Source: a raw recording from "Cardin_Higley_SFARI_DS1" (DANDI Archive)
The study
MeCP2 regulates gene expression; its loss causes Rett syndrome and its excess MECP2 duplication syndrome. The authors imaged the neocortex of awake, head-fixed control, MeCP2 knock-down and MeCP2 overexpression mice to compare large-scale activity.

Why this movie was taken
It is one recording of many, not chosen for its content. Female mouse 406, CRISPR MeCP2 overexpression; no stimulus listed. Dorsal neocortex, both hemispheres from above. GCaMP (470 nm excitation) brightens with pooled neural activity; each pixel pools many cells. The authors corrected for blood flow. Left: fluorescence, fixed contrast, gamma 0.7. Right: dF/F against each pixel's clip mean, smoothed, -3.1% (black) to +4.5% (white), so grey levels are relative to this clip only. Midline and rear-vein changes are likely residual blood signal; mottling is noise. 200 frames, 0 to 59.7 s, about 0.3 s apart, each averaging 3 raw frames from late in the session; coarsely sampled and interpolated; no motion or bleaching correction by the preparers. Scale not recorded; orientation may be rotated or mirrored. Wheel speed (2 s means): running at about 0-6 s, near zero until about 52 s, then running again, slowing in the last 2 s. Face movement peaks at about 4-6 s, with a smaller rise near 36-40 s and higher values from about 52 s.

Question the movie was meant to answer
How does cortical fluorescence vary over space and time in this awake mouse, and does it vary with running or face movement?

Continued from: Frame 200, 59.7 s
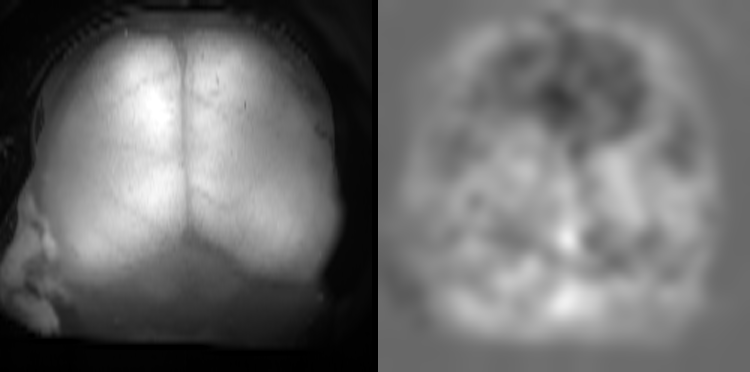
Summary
In awake neocortex, thalamic, callosal and neuromodulatory inputs coordinate activity across both hemispheres, and GCaMP reports the pooled calcium rise. During the first run, central cortex, probably limb sensorimotor, rose to about 3% above its clip mean on both sides by 1.2 s, then dimmed by 6.6 s. At rest the cortex kept swinging. It passed through troughs at 7.8 to 10.2, 21.6, 25.5, 33.3 and 50.4 s, with frontal areas, probably motor, staying near their mean at 21.6 and 28.2 s. It brightened broadly at 37.5 and 45.9 s without running. After running resumed, central and posterior cortex surged to about 4% at 53.4 s, beyond any resting level, and flared again at 59.1 to 59.4 s. Veins and tissue behind the cortex joined most large swings, often within 0.3 s, so residual blood signal is probably mixed with neural activity throughout. The vessels barely shifted sideways, so in-plane brain movement explains little, though a focus change cannot be excluded.

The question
Partly. Cortical fluorescence varies mainly as one widespread, bilateral rise and fall over 0.3 s to several seconds, in which frontal areas change about a third as much as central ones. Across 2 s means, central signal rises with wheel speed (correlation about 0.76) and averages 2.2% above the mean in running periods against 0.7% below at rest. It does not track speed within a run, and the veins show the same link. At rest, frontal signal also rises with face movement (about 0.67), more than the rear veins do (about 0.26), yet the cortex dimmed at 4.5 s during the face-movement peak. Recordings of two control mice show similar midline, rear-vein and cortical brightening with running. With two runs and one mouse, the movie cannot separate neural from blood signal or show any effect of MeCP2.

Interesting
First, frontal areas stay near their mean while central and posterior cortex swings either way (21.6 and 59.7 s), and they tend to change slightly earlier, as in the recovery at 28.2 s and the fall at 39.0 s. Motor networks may switch state partly independently. Confidence is low, because a lagging blood signal in central cortex could mimic it, and another recording of this mouse does not show the frontal lead. GFP-only mice and frontal and posterior electrodes would test it.

Second, the large veins brighten during running, dim after the first stop and darken before the second run. In other mice they lose blood at locomotion onset (PMC11931294), and GFP, which does not report activity, also brightens then (PMC12119086). Confidence is moderate that much of this is non-neuronal, but low that the 49.2 to 50.4 s darkening is preparation, since similar troughs came without running. Vessel imaging aligned to many run onsets would test it.

Third, cortex and veins sometimes part: at 43.2 s the rear vein is bright while cortex is not, and at 51.9 s central cortex is low on both sides after the sinus recovers. Reduced synaptic drive is possible. Confidence is low, as local blood could lag. Simultaneous spike recordings and blood-volume imaging would separate these.

